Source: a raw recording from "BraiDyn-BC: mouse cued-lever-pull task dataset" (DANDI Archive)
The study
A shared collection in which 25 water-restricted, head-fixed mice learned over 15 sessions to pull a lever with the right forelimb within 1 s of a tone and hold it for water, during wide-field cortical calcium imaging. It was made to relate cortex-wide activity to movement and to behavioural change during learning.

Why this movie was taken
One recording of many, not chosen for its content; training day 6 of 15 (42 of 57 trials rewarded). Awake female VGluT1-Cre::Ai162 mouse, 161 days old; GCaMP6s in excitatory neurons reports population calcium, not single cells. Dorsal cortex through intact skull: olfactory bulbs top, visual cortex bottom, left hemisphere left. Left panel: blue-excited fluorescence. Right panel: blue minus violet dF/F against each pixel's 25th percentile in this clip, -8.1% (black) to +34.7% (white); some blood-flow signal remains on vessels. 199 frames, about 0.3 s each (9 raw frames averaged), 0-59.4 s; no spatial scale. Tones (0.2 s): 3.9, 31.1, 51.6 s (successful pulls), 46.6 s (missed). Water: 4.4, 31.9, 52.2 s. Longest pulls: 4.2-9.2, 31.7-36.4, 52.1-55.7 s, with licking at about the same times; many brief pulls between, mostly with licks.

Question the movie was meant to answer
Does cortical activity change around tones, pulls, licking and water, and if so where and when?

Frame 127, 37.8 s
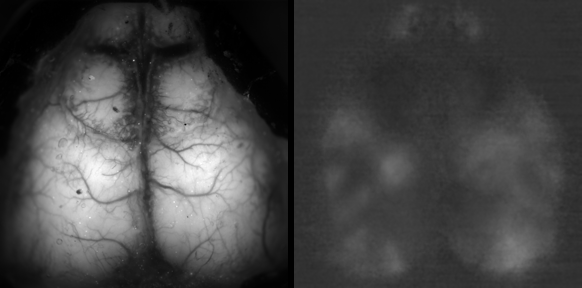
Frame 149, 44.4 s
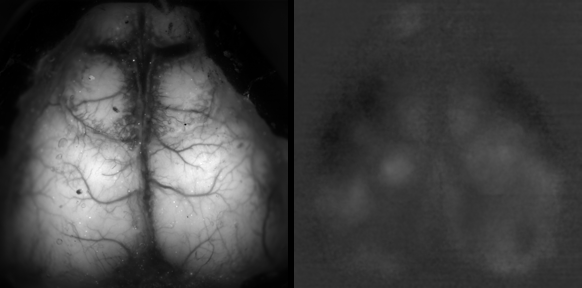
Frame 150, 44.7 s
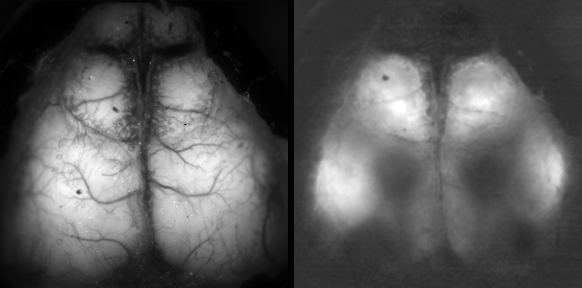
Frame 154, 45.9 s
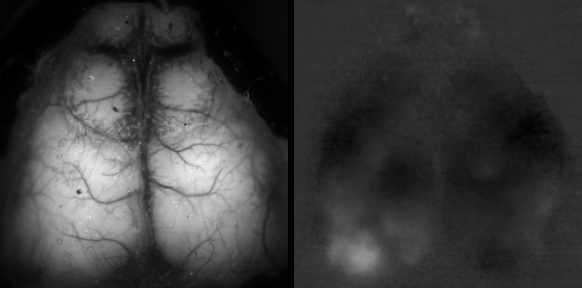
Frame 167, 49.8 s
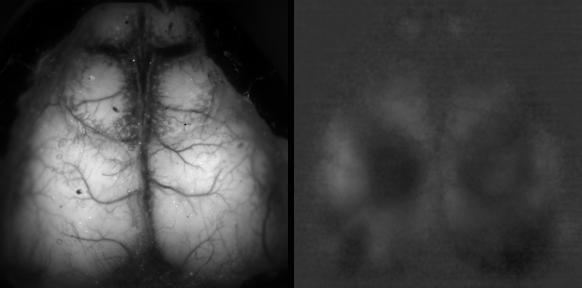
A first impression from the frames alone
Bursts seem absent for many seconds after water and return late in the inter-trial interval. Seen: after water at 4.4 s the next frontal-barrel burst is at 20.1 s (a posterior-weighted wave comes at 14.1 s). After water at 31.9 s the next is at 44.7 s, and after water at 52.2 s none occurs before the clip ends, the 58.2 s build-up fading at about 10%. Between these gaps bursts repeat every 4-5 s (20.1, 25.5, 29.7 s; 44.7, 50.1 s). Inference: drinking or reward arousal may hold the cortex out of the burst-prone state, which returns as the animal disengages. This could also produce the apparent burst-before-tone pattern without anticipation, because tones come late in the interval. Only two full intervals were seen.

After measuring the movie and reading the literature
Cortex-wide bursts pause for seconds after water
In one mouse on two training days, large brief bursts of cortical activity were absent for about eight seconds after each of seven water drops and returned later, but the same mouse also stopped bursting around a period of strong movement with no water, so water may not be the cause.

First, what could not be tested: whether reward causes the gap. These clips have no long unrewarded licking bout to compare, no pupil or face signal, and no second mouse with both bursts and enough time after water.

What is seen: the cortex of this mouse shows brief, large, bilateral activations centred on frontal and barrel cortex, 21-31% tall and about half a second wide in the main clip, equally present in raw blue fluorescence. Averaging nine raw frames may flatten them but cannot create a gap tied to water.

None of 15 bursts in two sessions falls within 8.3 s of seven waters, while 15 fall in the other 61.8 s. The first reader's 15.7 s gap is really 10.0 s, because the event at 14.4 s is strong in frontal and barrel cortex too; the third interval is censored at 7.2 s. A day of training later, first bursts come 8.5-12.5 s after water. The pooled result survives all windows and thresholds scanned (p=0.012 or lower), though the main clip alone does not reach 0.05, and smaller peaks of 10-12% do occur 6-8 s after water.

Drinking fills much of that time. In quiet gaps of at least 3.4 s, none of the four first gaps after drinking held a burst; nine of ten others did. Movement inside the two kinds of gap was equal, 0.69 against 0.69, whereas movement just before tended to be higher after water. Something outlasts the licking.

It need not be reward. In the rest session, without water in the session and after sufficient intake, 12 bursts occur, yet they stop for 23.7 s around strong movement and lever handling (p=0.024 against random placement). I infer that a sustained active or aroused episode holds bursts off. Against this, early rest bursts occur during above-average movement, and the movement link is not significant at every lag in every session.

The apparent anticipation of tones is explained. Nine of 11 tones follow a burst within 2.2 s, but the task delays tones after any pull, and shuffling burst delays between quiet gaps reproduces the count exactly.

What the bursts are is unsettled. Resting mice make brief whisker twitches. Size, spread and rate also resemble aberrant events in some GCaMP6 lines, the nearest known result (PMC5604087). What remains new is only their timing after water in one mouse. I did not find it in the source passages read or elsewhere. Quiet-state events reduced by arousal are familiar, so I score this modestly.

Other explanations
1. Reward- or drinking-specific suppression, the reader's inference (about 20%). FOR: 0 of 15 bursts near 7 waters; quiet-gap difference with equal movement inside the gaps; bursts 2.9-4.0 s after unrewarded tones (50.1 s main; 7.5, 19.2, 29.4 s day 7). AGAINST: rest-session gap without water; unrewarded tones followed shorter contact, and two of those four bursts are themselves 8.5-10.4 s after a water.
2. Dead time only: drinking fills the interval and bursts need about 2 s of quiet (about 10% alone). FOR: most bursts come 1.5-2.8 s after the last contact; only 11.1 s of quiet falls early. AGAINST: 0 of 4 against 9 of 10 quiet gaps.
3. Chance in few clustered events (about 12%). FOR: one mouse, two one-minute clips, window first chosen post hoc, main clip alone p=0.06-0.085. AGAINST: joint p=0.01 or lower for all windows 4-10 s and thresholds 10-18%.
4. Artefact (<3%). AGAINST: raw blue shows the same events, bilateral and patterned; map correlation 0.87 within main, 0.71-0.78 across sessions. Nine-frame averaging could lower narrow peaks but acts equally before and after water.
Identity of bursts, untested: whisker or face twitch (about 50%) or interictal-like events of GCaMP lines (about 35%). Size, brevity, antero-lateral bilateral spread and 0.1-0.2 Hz rate fit the latter; variable maps and 0.3 s sampling leave it open. No whisker, face or field-potential signal is available.

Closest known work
NEAREST: PMC5604087 (opened): large, brief, bilateral antero-lateral events at about 0.1-0.5 Hz in GCaMP6 lines, including 1 of 5 Slc17a7-Cre;Camk2a-tTA;Ai93 mice. Same: size, spread, rate. Differs: Ai162 is not in the tables read, and no timing relative to reward in the passages read. Left as new: only the timing, a gap of about 8 s after water in one mouse.
PMC13326863 (opened): brief whisker twitches with body twitch and pupil dilation. Differs: auditory cortex, no reward timing in the passages read.
PMC10238096 (opened): rest has frequent brief (<0.5 s) whisker twitches; cholinergic and noradrenergic axons track arousal. Differs: axons, no reward interval in the passages read.
PMC9671502 (opened): wide-field imaging in self-initiated lever pulls for water; warns that recent pulls shape later traces. Same: lever-history confound. Differs: no post-water burst gap in the passages read.
PMC12307678 (opened): the source; no such analysis found.
PMC5550430 (not opened; abstract only): interictal events in drug-induced focal seizures.

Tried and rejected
Anticipation of tones: rejected as needed. A burst falls within 2.2 s before 9 of 11 tones (more than circular shift, p=0.015-0.025), but shuffling burst delays among burst-containing quiet gaps gives the same count (8.0 against 8) and burst-to-tone jitter no larger than the real one (SD 0.36 against 0.39 s, p=0.67). The two tones without a burst are the first after water on day 7 (15.2, 26.5 s). This fits the no-pull rule that delays tones.
Threshold and window scan: the result holds at 10-18% and 4-12 s, but at 10% the gap is no longer empty beyond 6 s, and at 12% one 12% peak falls 8.0 s after water (16.8 s, day 7).
Current movement as the explanation: not supported inside quiet gaps (0.69 against 0.69, p=0.72).
Artefact: rejected using raw blue, no repeated frames, little saturation.
Other mice with adapted regions: no comparable post-water test.
Searches for post-reward suppression and discharges in reward tasks found no match.

